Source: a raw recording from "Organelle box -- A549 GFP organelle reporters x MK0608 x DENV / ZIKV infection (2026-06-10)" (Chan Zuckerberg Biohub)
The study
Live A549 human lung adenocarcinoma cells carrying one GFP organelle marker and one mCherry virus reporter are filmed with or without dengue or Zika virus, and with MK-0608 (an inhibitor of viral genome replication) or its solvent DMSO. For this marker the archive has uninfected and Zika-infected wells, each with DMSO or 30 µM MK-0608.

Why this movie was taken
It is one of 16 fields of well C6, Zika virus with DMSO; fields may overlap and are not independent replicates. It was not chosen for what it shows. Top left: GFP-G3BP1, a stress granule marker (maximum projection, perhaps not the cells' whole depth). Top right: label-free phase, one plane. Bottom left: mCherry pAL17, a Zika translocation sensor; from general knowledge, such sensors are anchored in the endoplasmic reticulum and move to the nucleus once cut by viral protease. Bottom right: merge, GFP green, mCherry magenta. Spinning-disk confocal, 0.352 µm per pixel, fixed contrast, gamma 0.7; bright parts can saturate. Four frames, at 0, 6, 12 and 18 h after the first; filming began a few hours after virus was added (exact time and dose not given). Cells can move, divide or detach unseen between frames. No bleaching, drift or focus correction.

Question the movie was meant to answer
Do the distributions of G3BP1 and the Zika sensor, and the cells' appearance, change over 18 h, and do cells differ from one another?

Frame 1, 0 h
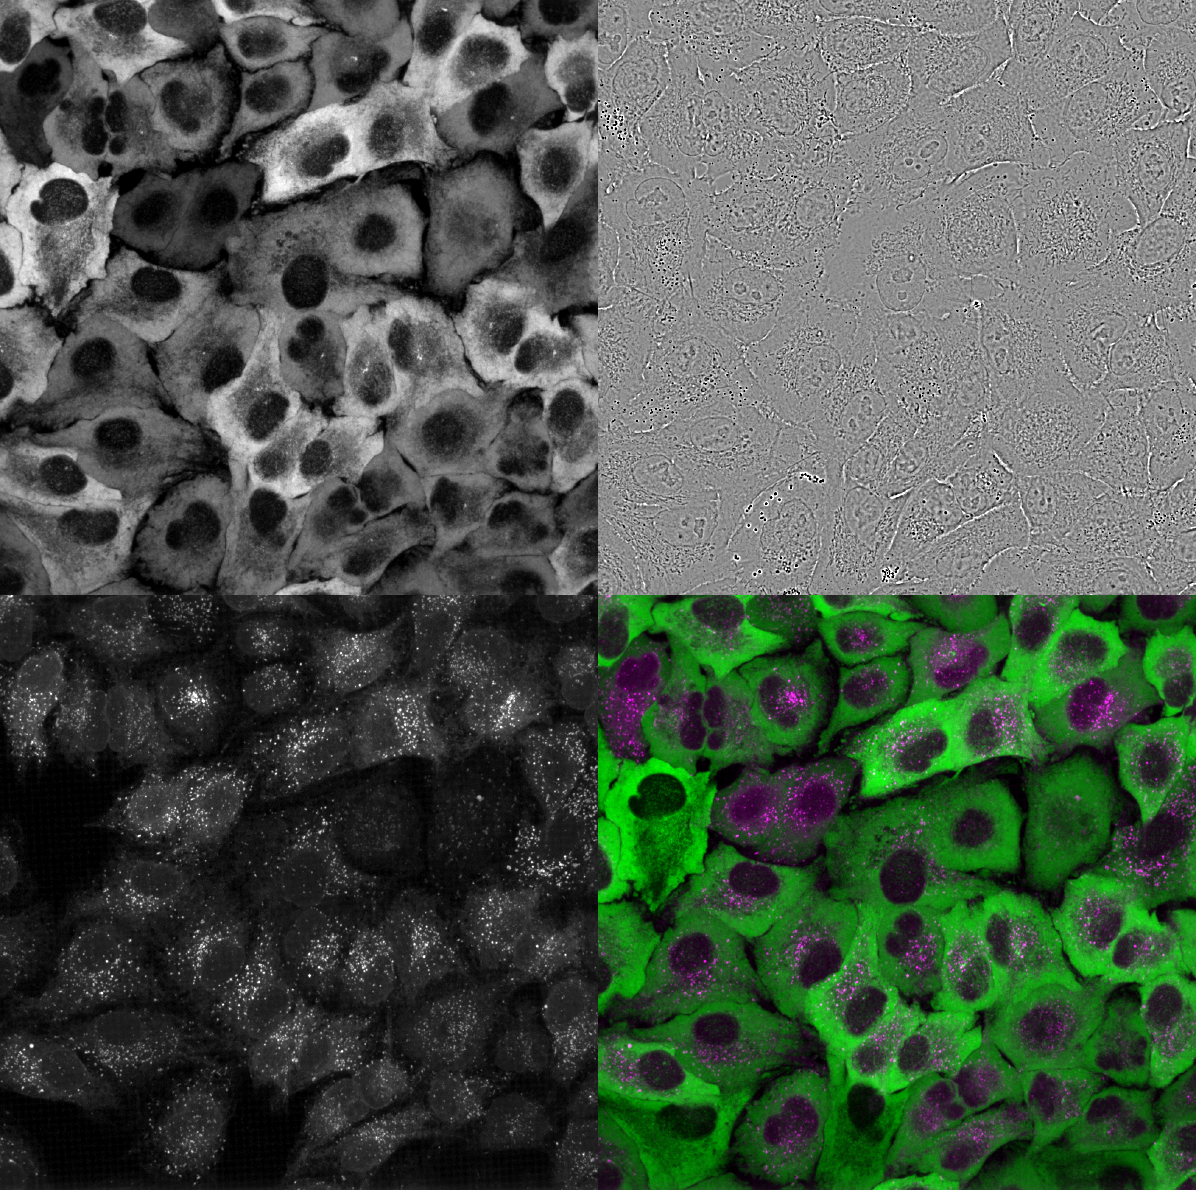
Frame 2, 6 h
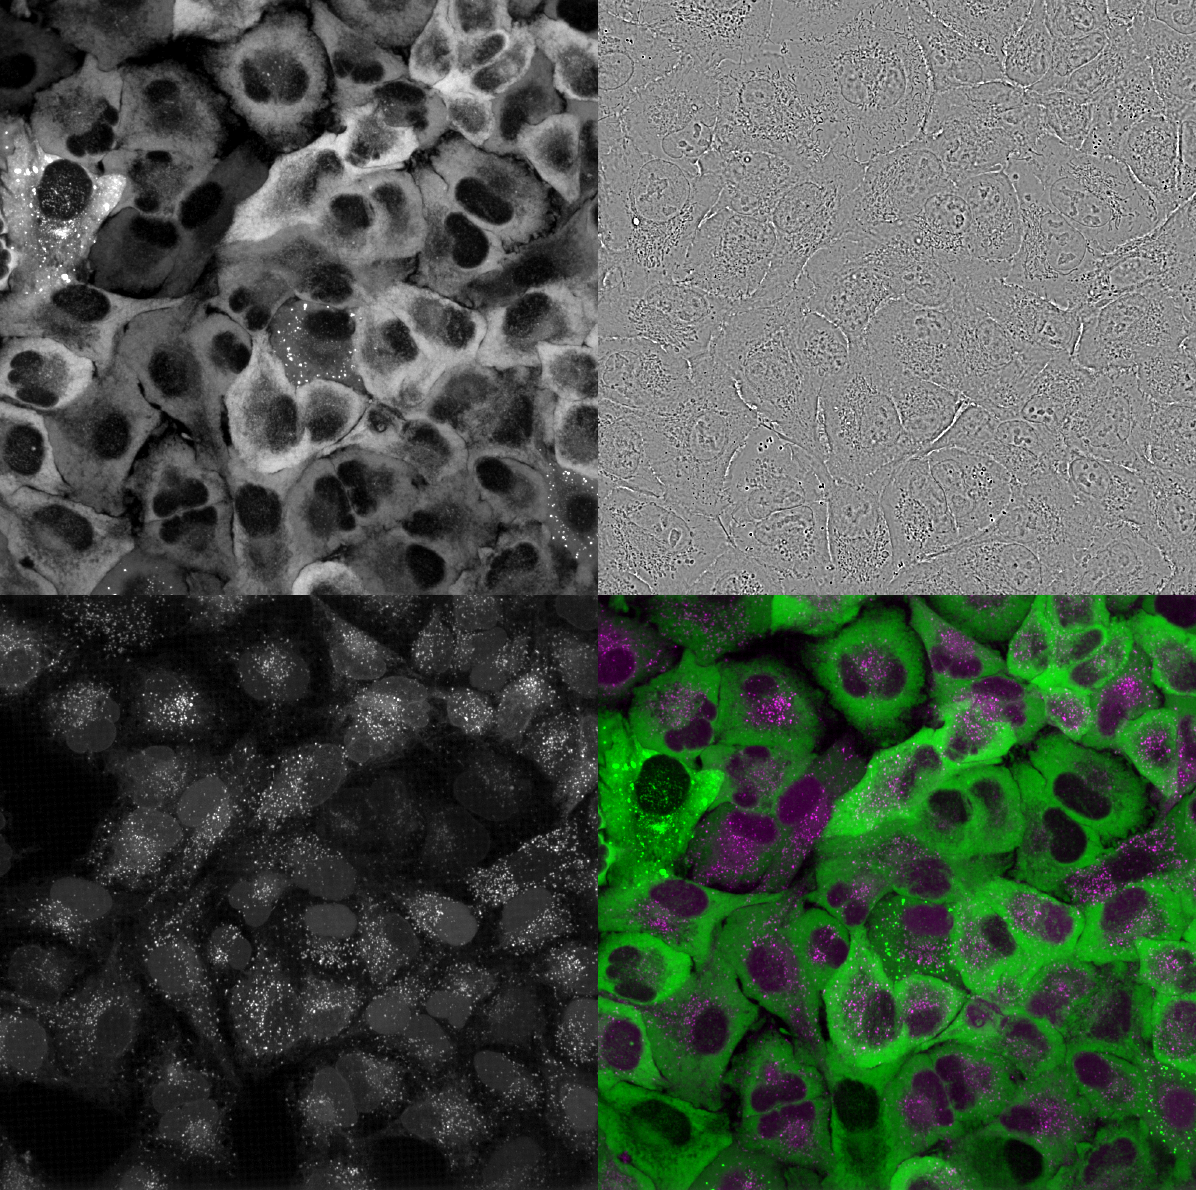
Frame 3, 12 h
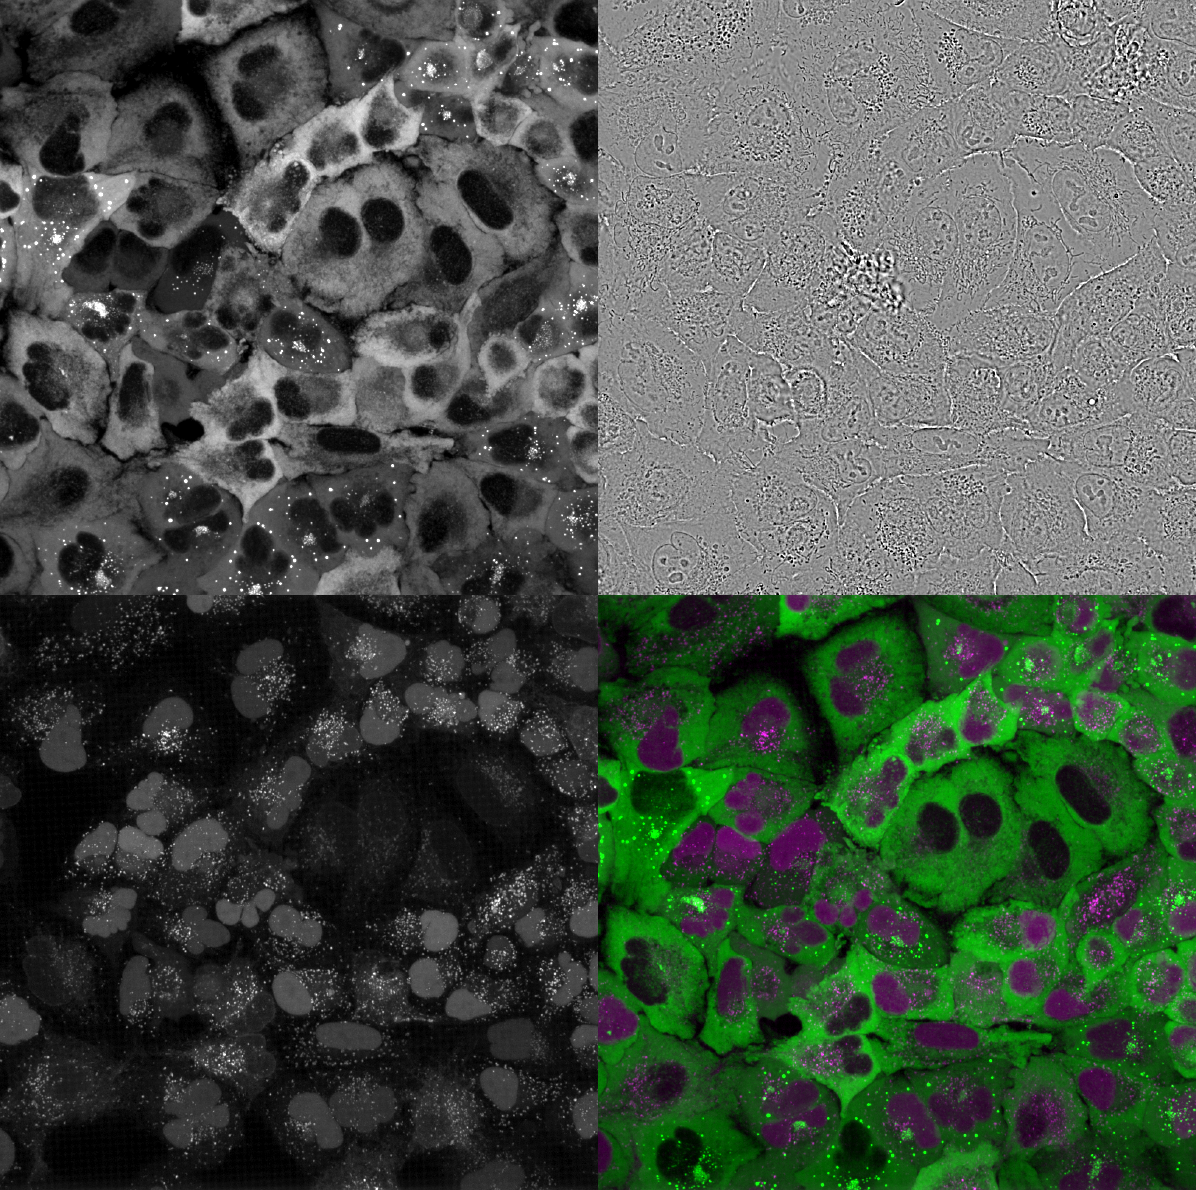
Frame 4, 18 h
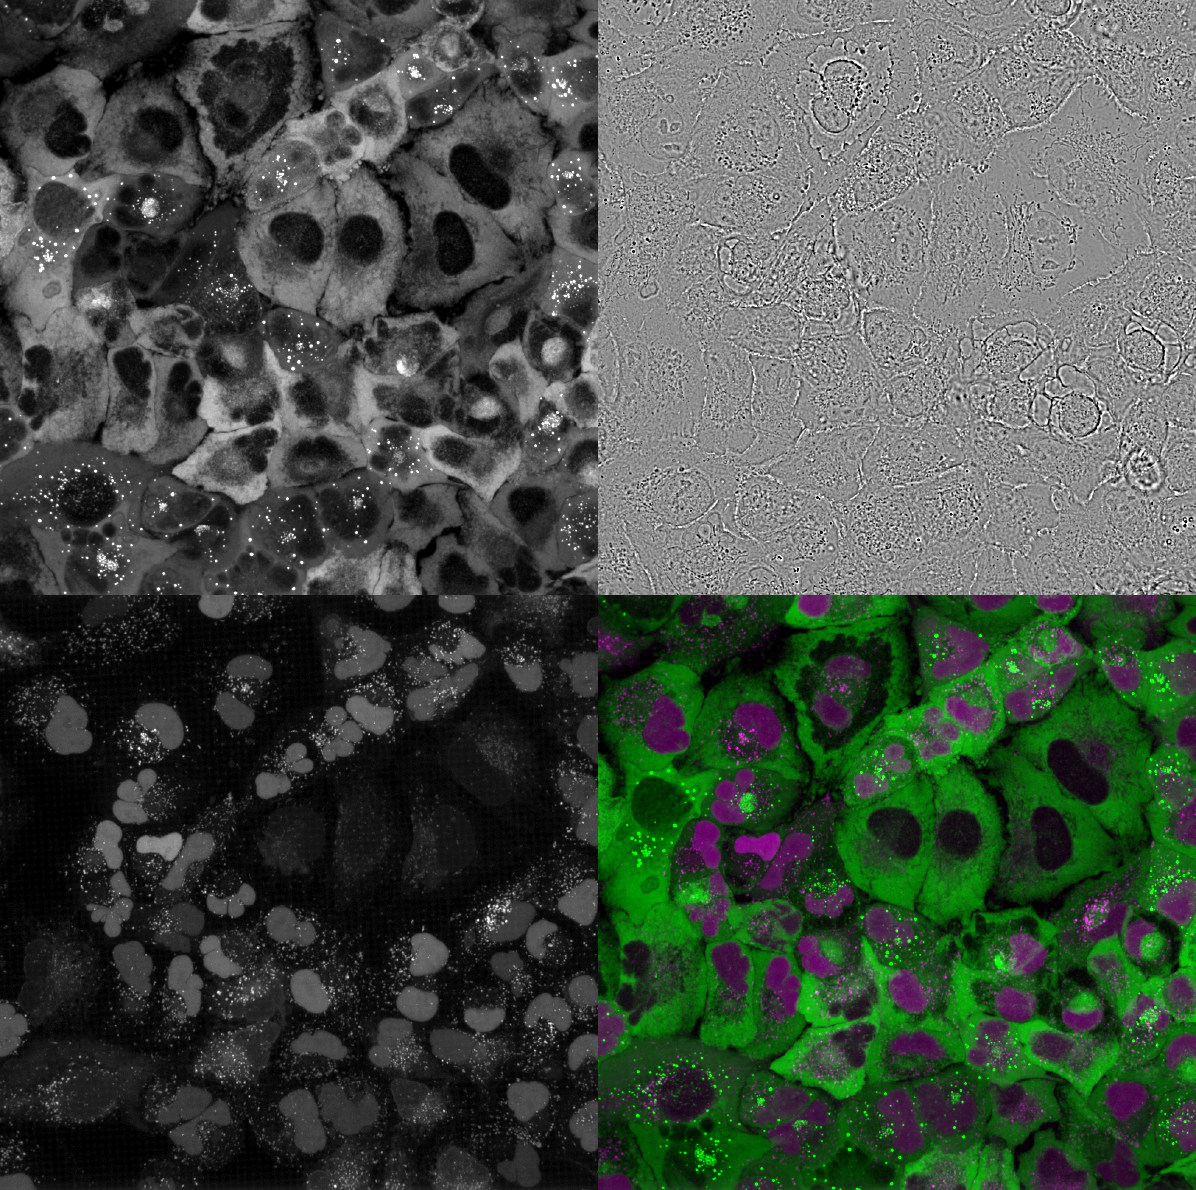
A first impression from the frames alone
G3BP1 foci come in different forms: coarse, separated round foci, fine dust-like foci and irregular juxtanuclear clusters. The left-margin cell at 12 h has large, round, well-spaced peripheral foci plus an irregular cluster. At 18 h the dim cell left of centre has much finer foci, and the large lower-left cell has many small ones spread around its nucleus. Granule form thus differs between cells, and two forms can share one cytoplasm. In A549 cells double-stranded RNA can produce RNase L-dependent bodies as well as stress granules, and these differ in size and shape. The movie may therefore contain a mixed response, set by pathway, granule age or G3BP1 level.

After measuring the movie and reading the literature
Protein specks in Zika-infected cells vary in form
In Zika-infected lung cells the stress-granule protein G3BP1 gathers into bright specks that are scattered, clumped or both, and differ a little between cells, but the measured sizes form one continuous range rather than separate kinds.

The claim of different G3BP1 granule kinds needs molecular tests (TIA1, eIF3, poly(A) RNA, RNase L and PKR knockouts, cycloheximide) that this dataset cannot supply. What follows concerns appearance.

Infected A549 cells in this field gather G3BP1 into bright specks. This depends on viral replication: compact bright foci rise from 0-1 to 254-348 per field in four of four Zika + DMSO fields, and stay at 1-4 in one uninfected field and one Zika field with the inhibitor. The four share a well, so this is one biological sample.

The first reader's arrangements are there. The left-margin cell has larger, brighter foci, the dim cell finer ones, and the lower-left cell many small ones. A large clump together with small scattered foci was measured in 10 of 20 outlines at both 12 and 18 h. Clustering of compact foci beyond chance was found in only 4 of 17 and 9 of 19, a count that leaves out fused clumps.

Separate kinds are not shown. Cell identity explains 10-11% of the variation in isolated-focus brightness; this is above shuffled labels, so cells do differ, but most variation is inside each cell. A two-class fit is preferred at 18 h, yet one simulated class, clipped as this display clips, gives as strong a preference in 37.5% of runs. Foci are about two pixels wide and 38-48% of bright ones are clipped, so 'round' and 'dust' may come from the reduced, gamma-adjusted maximum projection; projection can also stack foci into a cluster. A coarse-looking cell in C6_2 falls within the range of main-movie cells once measured the same way.

Age and G3BP1 level do not fully explain the differences either. From 12 to 18 h isolated foci brightened in 10 of 14 matched cells, but not among unclipped foci (8 of 14), and only 2 of 14 had fewer and larger foci. Focus brightness follows cytoplasmic GFP (rho 0.53, 0.45), but not in unclipped foci; simulated clipping does not create that correlation.

The likeliest identity of most foci, by inference, is RNase L-induced bodies. The nearest paper opened, PMC10830107, describes these as smaller and rounder than stress granules and the usual response of A549 to dsRNA, with stress granules in 10% of Zika-infected cells. RLB-like bodies can arise without RNase L. Clusters did not match sensor puncta in 0 of 6 cells above all shifted controls, and G3BP1 was reported not enriched in Zika replication organelles. What is left as new is only a live description at 6 h steps; unclipped raw stacks and markers would be needed for more.

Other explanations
1. Mixed response, mostly RNase L-induced bodies with stress granules in a few cells (about 20%). For: between-cell share above chance; one coarse cell by eye in C6_2; both kinds known in A549. Against: that cell is within the range of main-movie cells; the two are described as generally mutually exclusive within a cell; no marker.
2. All canonical stress granules of different ages (about 10%). For: G3BP1 marks them; isolated-focus flux up in 10/14 cells. Against: only 2/14 show fewer and larger foci; unclipped foci show no change; small size. Cycloheximide untested.
3. Imaging makes the apparent classes (a contribution likely, about 50%; as sole cause about 10%). For: 2-px foci, 38-48% clipped; simulated clipping mimics two classes. Against: it does not reproduce the correlation with GFP; clusters span many pixels.
4. Juxtanuclear clusters are G3BP1 at viral replication sites (about 10%). For: position in the nuclear hollow, by eye. Against: correlation with mCherry puncta above every shifted control in 0 of 6 cells (the sensor is not a replication marker); G3BP1 not enriched in Zika replication organelles.
5. Smooth juxtanuclear G3BP1 balls at 18 h are collapsing cells, not granules (by eye; not counted).

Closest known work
Nearest: PMC10830107 (opened in passages): A549 with Zika or West Nile virus; RLBs smaller and more spherical than stress granules; A549 make only RLBs to dsRNA; 10% of Zika-infected cells contained stress granules at 24 h; G3BP1 not enriched in replication organelles. Same: cells, virus, protein. Differs: fixed infected cells, with knockouts and markers. Left as new: only a live per-cell description at 6 h steps; no new kind of granule.
PMC7008361 (opened in passages): RLBs against stress granules after poly(I:C), live; RLBs fuse. No Zika in the passages read.
PMC11234502 (opened in passages): review; RLBs in Zika, dengue and West Nile infection hold subgenomic RNA (citing Watkins and Burke 2024, not opened).
PMC13336449 (opened in passages): Zika/dengue in A549; RLBs; sfRNA condensates about 1 µm with G3BP1.
PMC13426940 (opened in passages): adenovirus mutants give SG-like or RLB-like granules in A549.
PMC6613768 (opened in passages): about 10% of Zika-infected cells with SG foci.
PMC8177694 (opened in passages): RNase L response differs between cells; no G3BP1 granules in those passages.
Not opened: PMC5531678, PMC7307175.

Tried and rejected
Whole-panel object count: picked up cell edges in controls. General coarsening with age: fewer and larger in 2/14 cells; gone in unclipped foci. Two size classes: reproduced by a single clipped population in 37.5% of simulations. Coarse C6_2 cell as a numerical exception, and display clipping as cause of the GFP correlation, both in my first draft: withdrawn after a check. Sensor puncta at G3BP1 clusters: 0/6 cells above all shifts. Focus flux against mCherry: rho 0.06, -0.03. Limits: hand-drawn ellipses include some neighbours and miss edges; cells matched over 6 h by position only.

